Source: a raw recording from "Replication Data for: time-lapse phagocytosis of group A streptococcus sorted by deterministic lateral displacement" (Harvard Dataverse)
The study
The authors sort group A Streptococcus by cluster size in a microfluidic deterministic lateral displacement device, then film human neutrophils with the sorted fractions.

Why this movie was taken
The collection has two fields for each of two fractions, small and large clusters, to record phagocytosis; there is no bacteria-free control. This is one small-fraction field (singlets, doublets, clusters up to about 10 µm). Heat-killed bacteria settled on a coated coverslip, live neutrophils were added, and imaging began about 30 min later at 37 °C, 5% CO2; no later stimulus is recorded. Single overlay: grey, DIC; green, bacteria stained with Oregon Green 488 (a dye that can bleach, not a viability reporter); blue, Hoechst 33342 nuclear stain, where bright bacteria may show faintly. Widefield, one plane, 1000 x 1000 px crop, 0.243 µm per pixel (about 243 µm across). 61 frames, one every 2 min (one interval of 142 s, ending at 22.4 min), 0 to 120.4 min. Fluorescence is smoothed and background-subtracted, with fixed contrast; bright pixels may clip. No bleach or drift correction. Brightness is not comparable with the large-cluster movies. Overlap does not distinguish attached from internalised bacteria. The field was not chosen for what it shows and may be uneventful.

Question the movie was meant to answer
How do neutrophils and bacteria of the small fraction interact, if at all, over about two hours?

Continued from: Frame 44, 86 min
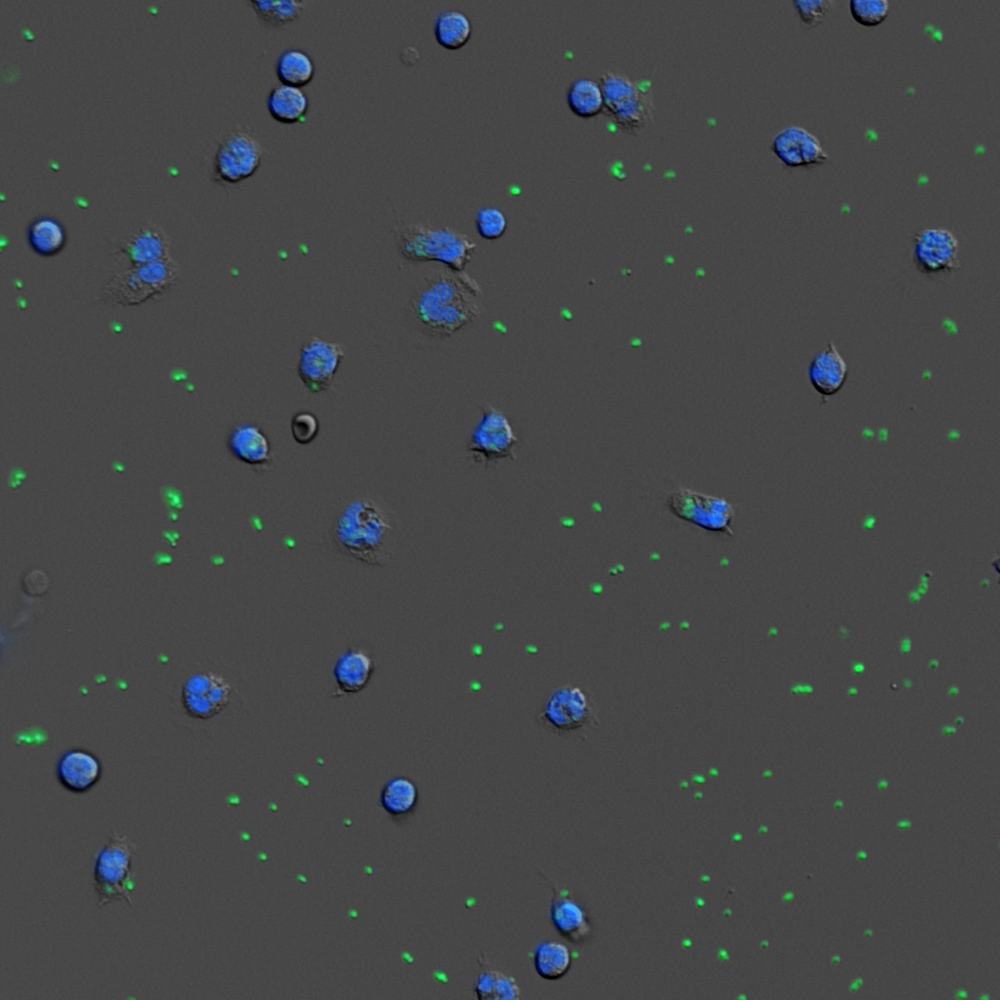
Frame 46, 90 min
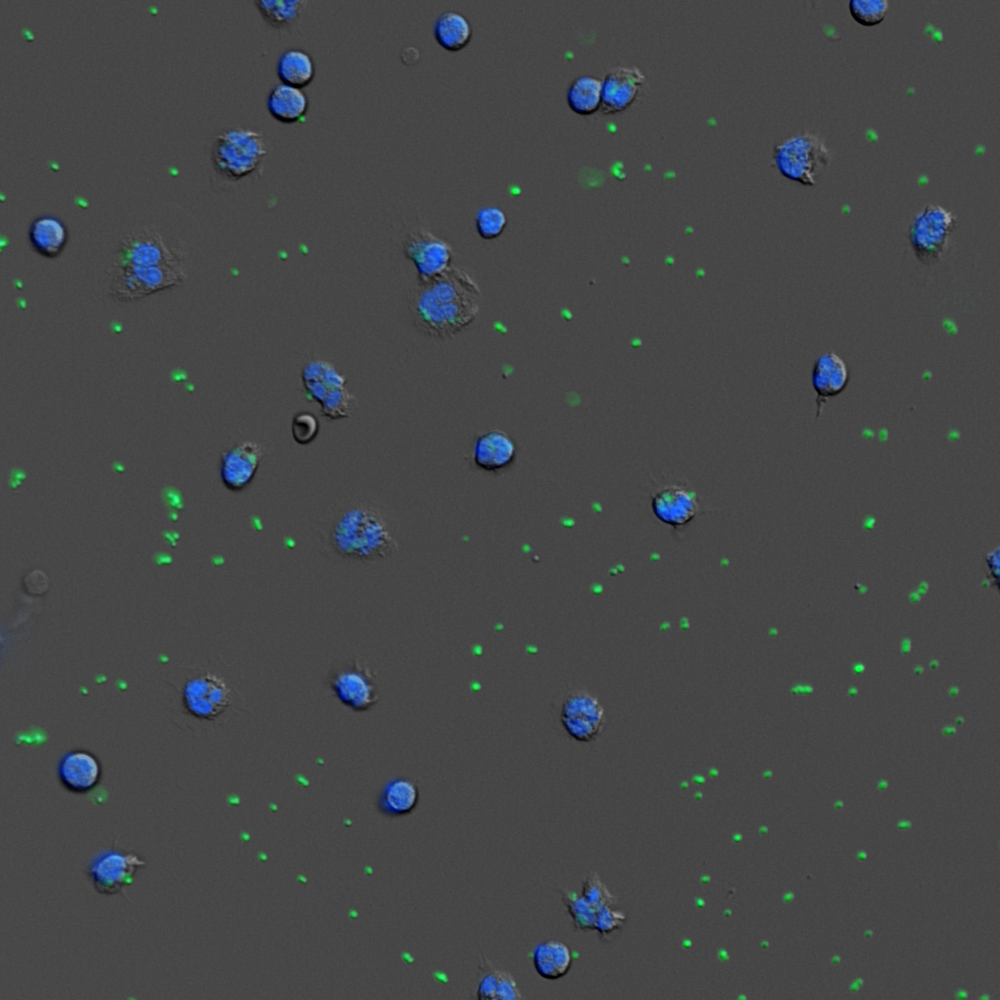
The neutrophils are consolidating cargo already caught, and I see no clear new capture. The crawler that towed a clump against the upper round cell reorganises around it: the clump moves to a different side of the cell at 88 min, and by 90 min it no longer stands out at the border, with Oregon Green signal now over the body near the nucleus. Receptors and actin probably drew it inward, so engulfment may have progressed, though the weaker signal could mean defocus or partial loss.

A heavily loaded crawler goes from elongated to spread to compact, keeping its cargo, while the lower-left cell still holds a bacterium at its edge, so cargo handling stays uneven. The neutrophil above the lower round cell extends several protrusions by 90 min, its nuclear lobes spread apart. The cell with two pointed ends resolves into one tail, probably as contractility concentrates there.

One smooth round cell bulges at 88 min and is smooth again at 90 min, another unsustained polarisation. Other round cells stay unchanged, blurred clusters keep settling, and a lone bacterium vanishes without a crawler.

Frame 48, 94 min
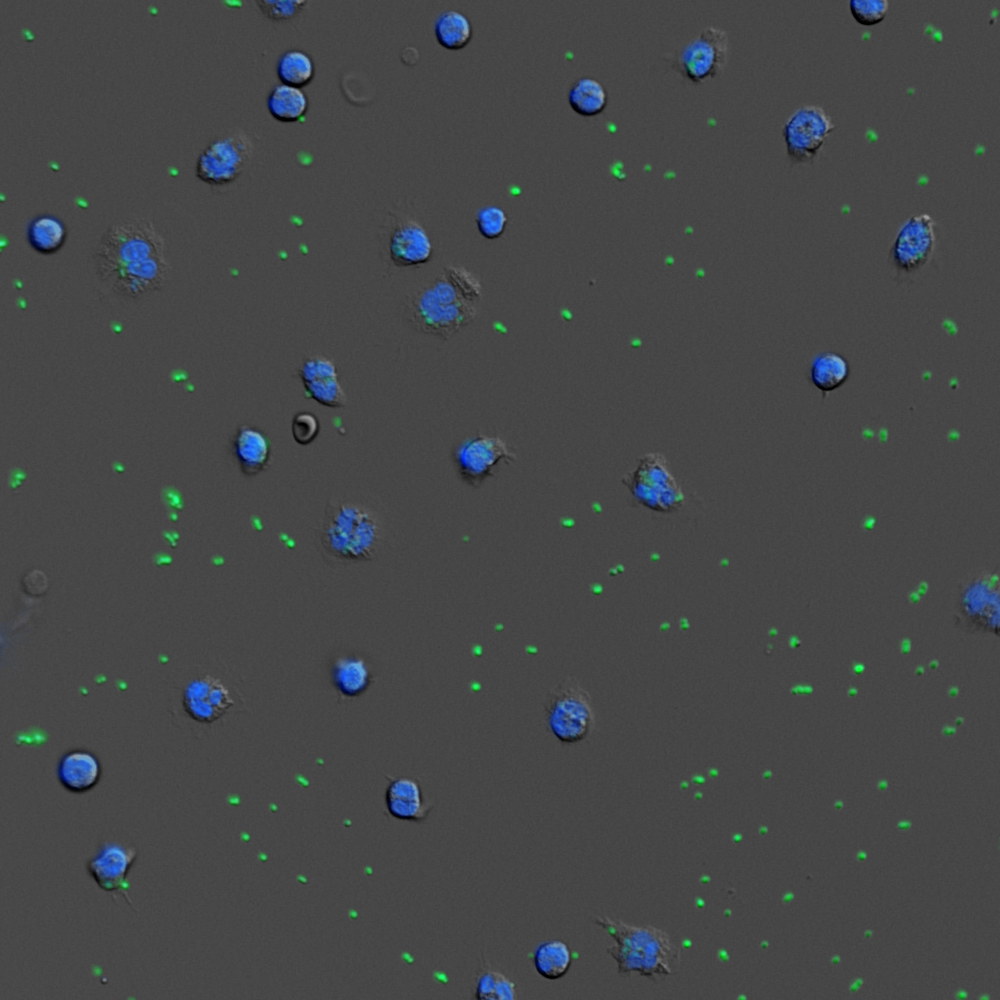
The neutrophils are mainly carrying and repositioning earlier cargo, with no clear new capture. The crawler that reorganised around its clump leaves the upper round cell by 92 min and is about 20 µm away by 94 min. Its Oregon Green signal now lies over the nuclear lobes and moves with it, strengthening the case for engulfment. The round cell left behind is still smooth after this contact. By contrast, the lower-left cell still has its bacterium at the edge, now beside trailing fibres, probably surface-bound.

The neutrophil above the lower round cell resolves its several protrusions into one axis: by 92 min it has a pointed rear, and by 94 min a broad front, with signal in the tail. One front has probably outcompeted the others.

The neutrophil that keeps spreading and rounding in place becomes oval at 92 min and grows small protrusions by 94 min. This is another attempt at polarity by a cell already activated, not a resting cell waking late. A tailed cell meanwhile pulls in and rounds up. Nine others stay round. Clusters still settle, and several bacteria vanish without a crawler.

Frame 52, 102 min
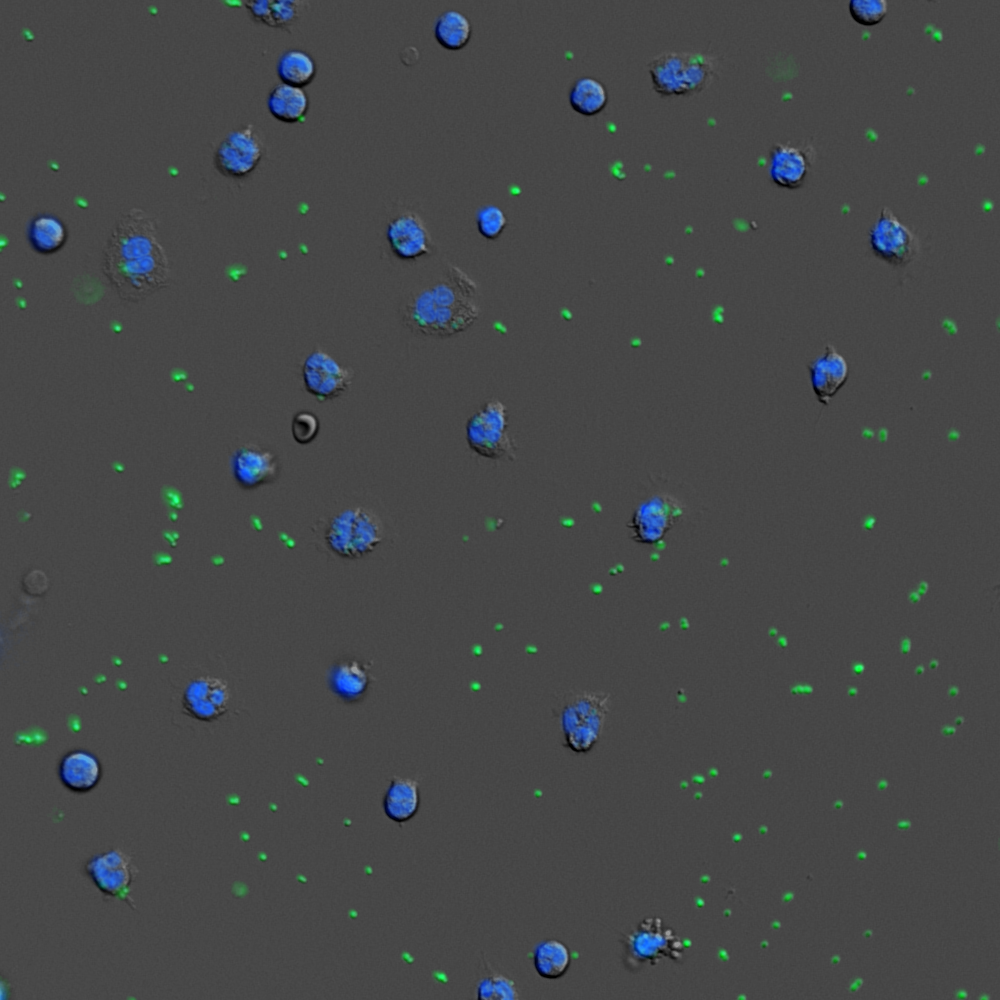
One neutrophil is changing in a way not seen so far. The cell above the lower round cell, broad-fronted and carrying cargo at 94 min, contracts by 96 min and is drawn out narrow by 98 min. It bears knobby protrusions at 100 min and a ring of rounded blebs by 102 min, its Hoechst signal more compact and brighter. Myosin contraction has probably driven membrane off a weakened cortex. Early death, possibly apoptosis after phagocytosis, is one explanation, but blebbing can be reversible and compaction alone concentrates Hoechst.

Elsewhere the neutrophils still crawl and haul cargo. The heavily loaded cell moves down to touch a free bacterium by 102 min, not yet clearly taken. The cell that carried the clump from the upper round cell spreads with its signal retained. Another briefly stretches against the large spread cell, then withdraws.

The tailed cell that had rounded up elongates again, and the blurred round cell grows protrusions. Nine others stay round, and clusters keep settling.

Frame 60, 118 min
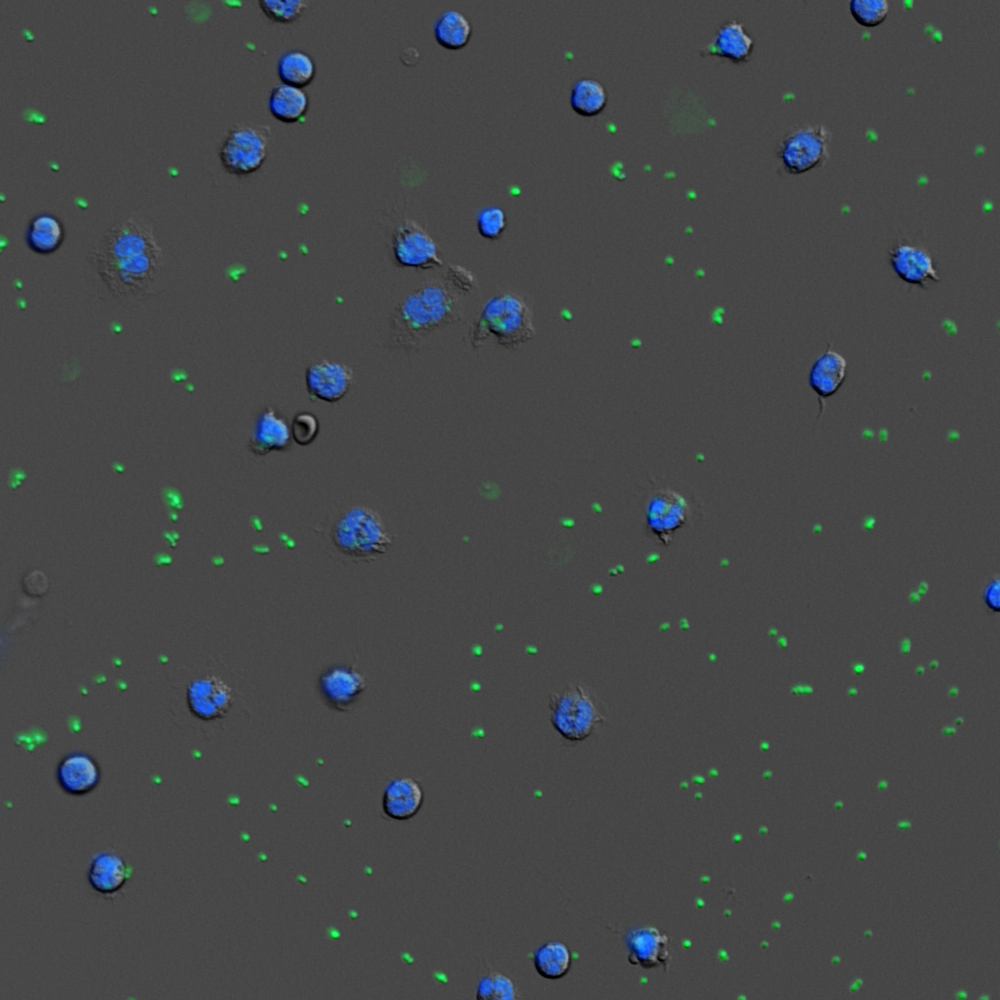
The neutrophils are still capturing bacteria late in the movie, but seldom. The central crawler compacts at 104 min, extends and forms a long tail by 112 min, then reaches the large spread cell by 114 min. By 118 min it has spread over the site of a bacterial pair that had lain untouched beside that cell, and carries Oregon Green signal there, though some of it may be its older tail cargo and internalisation is unproven. Another neutrophil meets a newly arrived bacterium, has it at its edge at 104 min, and by 106 min the bacterium is gone, probably taken, although no signal shows.

The large spread cell draws away from its upper lamella, leaving a ruffled, anucleate patch, either a shed fragment or lamella still joined by a thin strand.

The blebbing cell keeps its blebs through 116 min; by 118 min they are fewer. At 116 min about half of its Hoechst signal lifts out of focus without the total growing, so its own nucleus has probably been displaced as the cell heaves. Such persistence favours injury or early death over a brief contraction, but partial recovery is possible.

The cell near the red cell rounds up out of focus, then re-spreads against it, leaving it intact. The lower-left cell rounds with its bacterium still at the edge, so engulfment may have stalled. Nine cells remain round.

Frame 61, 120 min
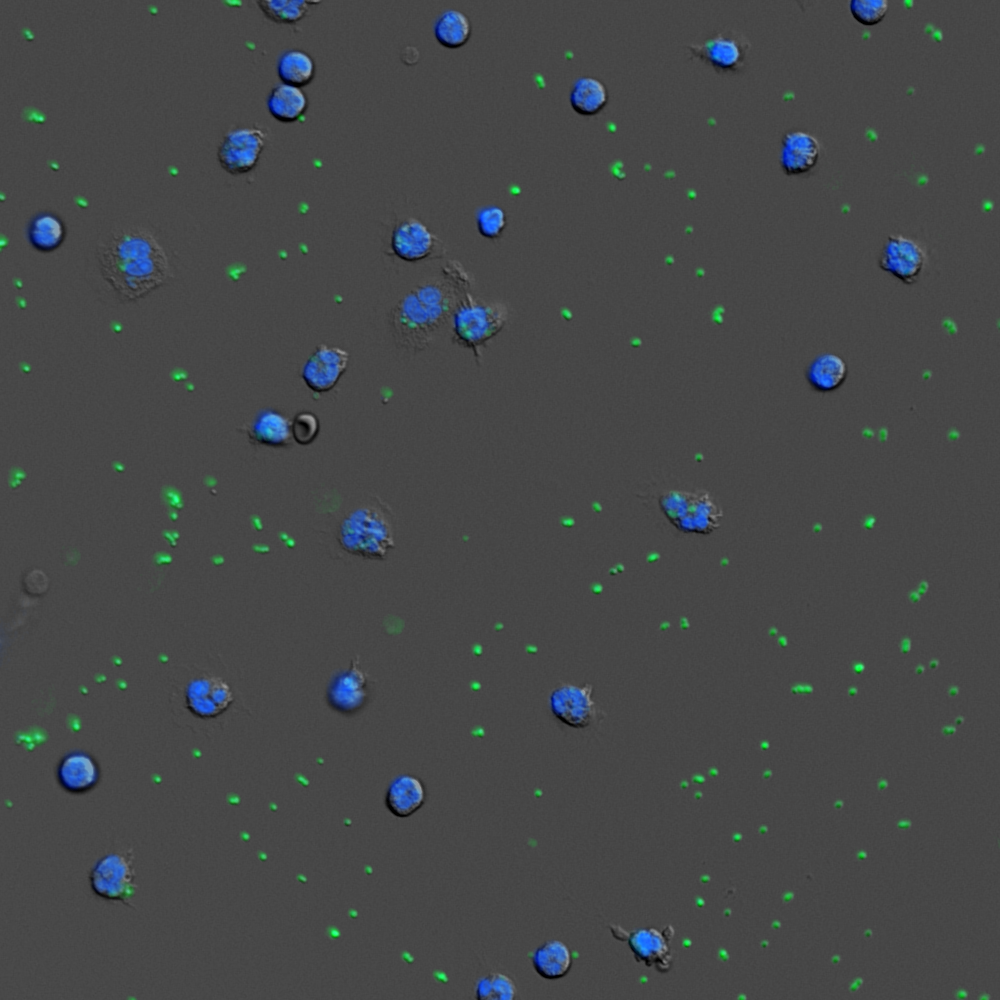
The neutrophils end the movie still changing shape and holding cargo, with no clear new capture. The heavily loaded cell lengthens and advances about 6 µm, its nuclear lobes separating while Oregon Green signal stays among them, as expected of cargo in phagosomes. The crawler beside the large spread cell draws closer, keeping its cargo. The ruffled patch now appears joined to the pair by thin strands, making a fully shed fragment less likely.

The blebbing cell now carries knobbed, stalk-like protrusions around Hoechst signal that is back in focus and compact. This weakens the case for recovery and favours injury or early death, though there is no death marker. The two-tailed cell withdraws both tails and rounds, while the lower-left cell respreads with its bacterium still near its edge.

Most round cells remain unchanged and bacteria still arrive. Over two hours, motile neutrophils captured small clusters on contact, often at first and rarely later as they slowed. Uneven activation and chance encounters also left many bacteria free; internalisation remains unproven.

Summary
Human neutrophils adhered, polarised and crawled over the coverslip, capturing heat-killed streptococci on contact. At 0 min most cells were round; many flattened and began migrating by 8 min. Actin-driven fronts and contractile rears probably powered their repeated cycles of spreading, rounding and turning.

Crawlers picked up singlets, pairs and clumps, including a roughly 12 µm cluster at 10-16 min. Oregon Green signal often moved with the cells and gathered among nuclear lobes (22, 38 and 70 min), as expected of phagosomes. Binding was sometimes incomplete: cargo trailed in tails, was apparently shed at 28 min, or stayed at a cell's edge. One cell held a clump at its margin until it was drawn against the nucleus at 82-86 min.

Capture was mainly an early event. About 45 settled bacteria or clumps disappeared under or beside a cell in the first hour, but only about six in the second, although settled bacteria had become more numerous. Crawling slowed in parallel. About nine cells stayed largely round throughout, perhaps resting neutrophils or lymphocytes. Bacteria kept settling, so sharply focused free objects rose from about 60 at 0 min to about 140 at 120 min.

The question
Partly answered. Motile neutrophils interact with small-fraction bacteria by crawling into them, binding them and carrying them away. The best evidence is the 12 µm cluster (10-16 min), the successive pickups at 14-22 min, the bacterium drawn inward at 64-68 min, and cargo between nuclear lobes at 70 min. Untouched settled bacteria stayed put: only about five vanished far from any cell, so most other disappearances were newly arrived, loosely settled spots. Contact could also end without capture.

Chance encounter, uneven activation and slowing crawlers seem to limit uptake. One plane cannot prove internalisation, and continued settling hides uptake in the raw number of free bacteria. Without a bacteria-free control, activation cannot be assigned to bacteria, and this field alone cannot show whether cluster size matters.

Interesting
1. Captured bacteria lose their Oregon Green signal. The heavily loaded neutrophil's signal falls to about 40-45% between 40 and 120 min, while stationary free bacteria lose only about 15%, or somewhat more if clipping hides it, so bleaching alone is unlikely. One captured bacterium becomes faint within 8 min. Acidification is not the obvious cause: neutrophil phagosomes are known to stay near neutral (PMC7829662), and Oregon Green loses brightness only near pH 5 (PMC7570907). Myeloperoxidase-derived oxidants, which act on bacteria inside neutrophil-like cells (PMC5839695), could destroy the dye; degradation, loss or defocus are alternatives. Confidence: high for dimming, low for cause. Test with z-stacks, an oxidation-resistant co-label, and NADPH oxidase or myeloperoxidase inhibitors.

2. Crawling slows steadily from the start. Mean displacement per 2 min falls from about 9 µm in the first 10 min to 3 µm around 40-60 min and 1.5 µm after 106 min. A second small-fraction field slows less, and a large-cluster field also slows over three hours, so cluster size need not explain it. Cargo load, fading activation, stronger adhesion or light damage could contribute; Hoechst signal per cell roughly doubles, so dye load and its light sensitivity may rise too. Confidence: high for slowing, low for cause. Track cells with and without bacteria, with and without Hoechst, at different light doses, and relate speed to load.

3. One cargo-carrying neutrophil blebs from 100-102 min and ends with stalk-like protrusions and compact Hoechst signal. Its nuclear area shrinks by about a third with little change in total signal, so the brightening is mostly compaction. This could be early apoptosis after phagocytosis or injury. Confidence: high for persistent shape change, low for death. Test with annexin V, a membrane-impermeant dye, caspase inhibition and longer imaging.

